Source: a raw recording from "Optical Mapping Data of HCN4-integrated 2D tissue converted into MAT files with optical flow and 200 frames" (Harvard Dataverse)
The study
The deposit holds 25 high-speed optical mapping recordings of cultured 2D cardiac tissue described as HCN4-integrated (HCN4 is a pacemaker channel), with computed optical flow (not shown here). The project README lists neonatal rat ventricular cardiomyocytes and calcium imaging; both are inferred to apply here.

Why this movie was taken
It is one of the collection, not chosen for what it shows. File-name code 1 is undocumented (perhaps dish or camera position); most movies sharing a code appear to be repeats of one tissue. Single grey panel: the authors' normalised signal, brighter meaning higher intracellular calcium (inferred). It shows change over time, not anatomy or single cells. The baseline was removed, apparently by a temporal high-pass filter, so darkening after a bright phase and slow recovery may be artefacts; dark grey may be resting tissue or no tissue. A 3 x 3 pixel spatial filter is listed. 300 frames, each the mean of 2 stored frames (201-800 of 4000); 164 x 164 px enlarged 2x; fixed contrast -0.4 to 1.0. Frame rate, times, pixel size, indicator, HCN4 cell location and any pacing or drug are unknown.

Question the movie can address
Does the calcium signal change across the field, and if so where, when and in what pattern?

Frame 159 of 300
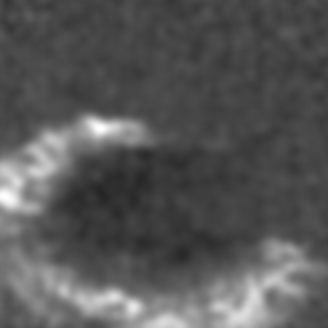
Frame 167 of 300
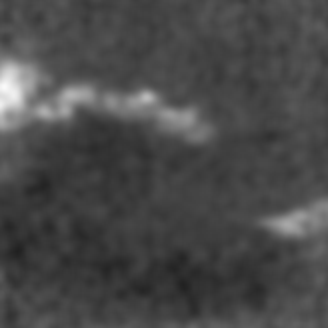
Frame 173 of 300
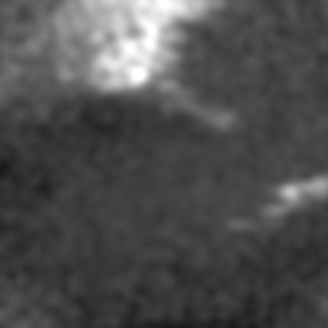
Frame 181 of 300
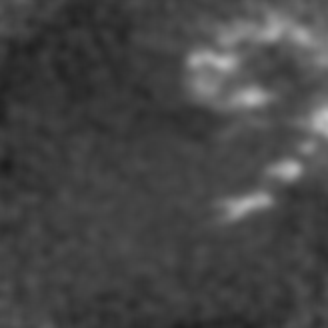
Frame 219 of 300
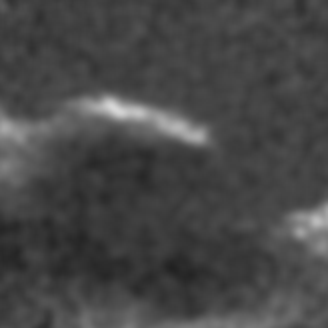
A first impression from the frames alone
The fast wave nearly fails at one rim, then beads and parallel fingers carry it across. Frames: the broad wave shrinks to a thin rim while calcium behind it decays. Separate beads then fire, and short parallel fingers enter the pocket (16, 71, 180, 235; later stage 126, 181, 291). The pocket then fills quickly (18, 77, 129, 240). The rim front is concave toward the pocket, which by established theory should help conduction, not slow it. Inference: a strip of sparse coupling is bridged by a few aligned strands, so excitation crosses late and in discrete steps without being blocked.

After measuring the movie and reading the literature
Calcium wave slows at a jagged, fixed line
In one recording of a heart-cell sheet, a calcium wave is held up for about the same time at the same jagged line in all six crossings seen, but most of its bright beads are fixed bright spots, nothing shows it close to failing, and such uneven conduction is already known from patchy heart-cell cultures.

What cannot be tested comes first. There is no stain, no reverse or slower pacing and no unbinned frame, so coupling, cell gaps and strands are inferred. Everything below concerns six crossings of one rim in one recording.

Excitation re-enters with a period of 54.7 frames, sweeps the top left quickly, then meets a slow patch at upper right. In 6 of 6 crossings it needs about 7.6 frames for 26 px, against 1.9 frames for 25 px in the fast zone. The delay lies on a jagged line. In the middle rows the jump is at x 93-94, in neighbouring rows at x 108-112. Nine of 13 rows have one jump and four have two. My earlier two-step description came largely from pooling staggered rows and is withdrawn. The lanes are real: row 31 fires last at x 99 in 6 of 6 crossings. By x 116 it is ahead of row 42 in 6 of 6, but ahead of row 22 in only 5 of 6 and by less than about half a frame. Single-row delays vary more than the pooled 0.12-frame spread, up to 8.3-11.3 frames in row 44.

The beads are largely a standing brightness pattern. Using a map from the other beats, front brightness follows it in 40 of 40 frames and variation falls by about half. Still, 101 of 269 beads are not within 2.5 px of a fixed peak, so some may be real timing structure. Nothing shows near failure: all six crossings succeed, and rim amplitude matches the pocket. Fronts also enter from the top, right and below.

The rim is not special: jumps cover 34% of the field and 31% of the rim. Three other movies have 1-2%, but do not look like the same tissue or field.

Discontinuous conduction through patchily connected tissue fits best (about 70%). Low excitability or incomplete recovery stays open. Weak signal at the jumps is partly optical mixing, trace-mixing tests are inconclusive, and alignment evidence is weak. Filtering and binning could blur or dim the steps but would not make the delay; the short excerpt cannot exclude rare failures.

The record does not mention this and no source paper was found. The nearest opened paper, PMC6438583, describes short delays, narrow paths and bulk excitation in fibroblast-rich rat cultures; PMC5554264 shows zigzag conduction. Only the details of this one rim remain new.

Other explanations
1) Low excitability or incomplete recovery: about 0.18. For: the wave is re-entrant. Against: no alternation and low box-delay spread in 6 crossings, long period (54.7 against 24-27 in other movies), but those movies are other tissue. Not excluded without pacing.
2) Source-sink load or curvature alone: about 0.07. A front concave toward the pocket should be helped (established theory), but local lanes could still face a load mismatch; untested.
3) Processing artefact as the cause of the delay: about 0.03. The same processing gives no jumps in the fast zone. Projection and averaging: the movie is a 2D view, 3 x 3 filtered and binned by 2 frames; these can blur steps, dim them and make double humps, but would not create a 7.6-frame delay. Bead appearance is largely a fixed-brightness effect. Pooling rows did produce my earlier 'two steps'. The 600-of-4000-frame excerpt cannot show rare failures.
4) Second layer or out-of-plane tissue: about 0.02, untested.
The thin rim is expected when a pulse of only slightly longer width (4.7 against 3.7 frames) travels about four times slower.

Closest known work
Nearest opened paper: PMC6438583 (selected passages). Rat ventricular cultures with many fibroblasts, calcium dye: at 66% non-conducting cells the wave is blocked at many sites, goes on after a short delay, and shows narrow pathways and bulk-excited regions. Same: local delay, narrow paths, then wider excitation. Differs: paced, more block, structure stained. Left as new: only the exact shape and repeatability of this one rim in a re-entrant circuit.
PMC5554264 (selected passages): zigzag propagation across aligned nanofibres. Same: uneven fronts. Differs: fibre direction known, not a late pocket.
PMC10604593 (opened, word search only): review of re-entry in culture; only its references were returned.
Not opened, abstracts only: PMC6004038 and PMC4452796 (re-entry in cultures), PMC6798176 (slowing and spatial averaging of optical upstrokes).

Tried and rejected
Two-step relay across the whole rim: withdrawn, 9 of 13 rows show one jump. Lane swap in all cycles: narrowed. All beads as fixed spots: narrowed, 168 of 269 beads. Near failure: no support in 6 of 6 crossings. Rim as unique barrier: rejected. Two-pulse mixing on single traces: inconclusive. Fibre alignment from mottle: weak. Match of 1211 to other movies: none convincing. The row profiles in a check failed through an indexing error and were rerun in a check.

